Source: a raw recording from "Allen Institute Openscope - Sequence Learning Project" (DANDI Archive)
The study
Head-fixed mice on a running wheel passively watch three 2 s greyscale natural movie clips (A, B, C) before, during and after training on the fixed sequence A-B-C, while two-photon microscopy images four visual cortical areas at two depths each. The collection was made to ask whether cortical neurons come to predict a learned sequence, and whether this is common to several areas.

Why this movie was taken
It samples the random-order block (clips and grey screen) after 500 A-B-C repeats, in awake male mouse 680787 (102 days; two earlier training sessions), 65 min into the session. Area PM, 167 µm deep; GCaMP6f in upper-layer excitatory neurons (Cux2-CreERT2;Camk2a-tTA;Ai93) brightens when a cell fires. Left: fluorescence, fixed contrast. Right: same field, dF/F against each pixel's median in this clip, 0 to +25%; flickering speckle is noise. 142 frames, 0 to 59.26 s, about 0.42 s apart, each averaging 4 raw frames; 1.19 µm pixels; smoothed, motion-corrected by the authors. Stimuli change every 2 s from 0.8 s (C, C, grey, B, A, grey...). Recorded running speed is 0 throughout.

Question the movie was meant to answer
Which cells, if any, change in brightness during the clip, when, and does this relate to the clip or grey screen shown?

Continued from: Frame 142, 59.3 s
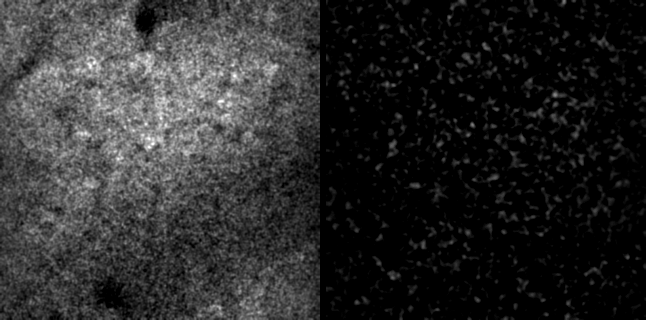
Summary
Layer 2/3 excitatory neurons in PM combine input from primary visual cortex [PMC8641241] and elsewhere. Their spikes admit calcium, which GCaMP6f reports as brightening that fades over several hundred milliseconds. Firing was sparse: usually no cell to two cells at a time and at most about six, typically for one to three frames, before others took over. Clips drove more of it than grey, with about 1.4 clearly active cells per frame against 0.3, and a diffuse signal about 6% higher. During the first two Cs, a cell below centre fired at the same delay (2.1 and 4.2 s) while many others differed. In the first two As, a central, an upper-edge and an upper-right neuron fired in the same order at 9.2 to 10.5 s and 19.3 to 20.6 s. Later showings often recruited few cells. The broadest later turnover, at 48.3 to 50.0 s, began in grey and continued through C. The population ended silent at 59.3 s, early in A. Vessels and resting somata stayed in register, so no tissue shift is needed to explain these changes.

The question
Yes, in part. Individual neurons clearly changed brightness, and firing was commoner in clips than in the 11 grey periods. Activity patterns were also slightly more alike for two showings of one clip than for different clips, a small difference but larger than any seen when clip labels were shuffled, with back-to-back showings left out.

Candidate clip-timed cells are the three A neurons above; a ring-shaped cell 0.6 s into B (21.4 and 45.4 s); an upper-left cell about 0.9 s into C (3.8, 35.7 and 49.6 s); and a right-of-centre cell 0.8 s into C (49.6 and 57.6 s). None fired in every showing. Other cells were not selective: the left-edge neuron fired in both C and B, and an upper-left neuron fired in B, in late A and in grey. With two to three repeats each, and no pre-training data for these cells, learning or prediction cannot be judged.

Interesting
1. The diffuse signal rose in all ten clips that followed grey, by about 1 to 22%, but usually not when one clip followed another. This fits neuropil input that responds to the appearance of an image and then holds or adapts. In primary visual cortex, neuropil responses are more reliable than those of nearby cells [PMC5519560]. Screen light is unlikely to be the main cause, since the first rise came later than the switch. Confidence is moderate; neuropil traces over the whole random block, sorted by the preceding stimulus, would test it.

2. Some neurons fired in grey, notably an upper-left cell at 24.8 to 25.2 s, when grey followed grey, and three cells at 48.3 s. Spontaneous activity, arousal without running or a late after-effect of a clip could explain this; expectation of a clip is only a guess. Confidence is high that they fired, low for the cause; pupil size and many grey-grey pairs would separate these.

3. Active duration differs between cells: the lower-right neuron stayed bright from 2.1 to 4.2 s, while the lower-left soma of 1.7 s faded within two to three frames. After an isolated peak, cells kept a median of about a third of their signal one frame later. Long events therefore probably mean continued firing, from lasting stimulus features or intrinsic persistence. Confidence is moderate for the difference, low for its cause; full-rate traces over many repeats, including shuffled clip frames, would test it.

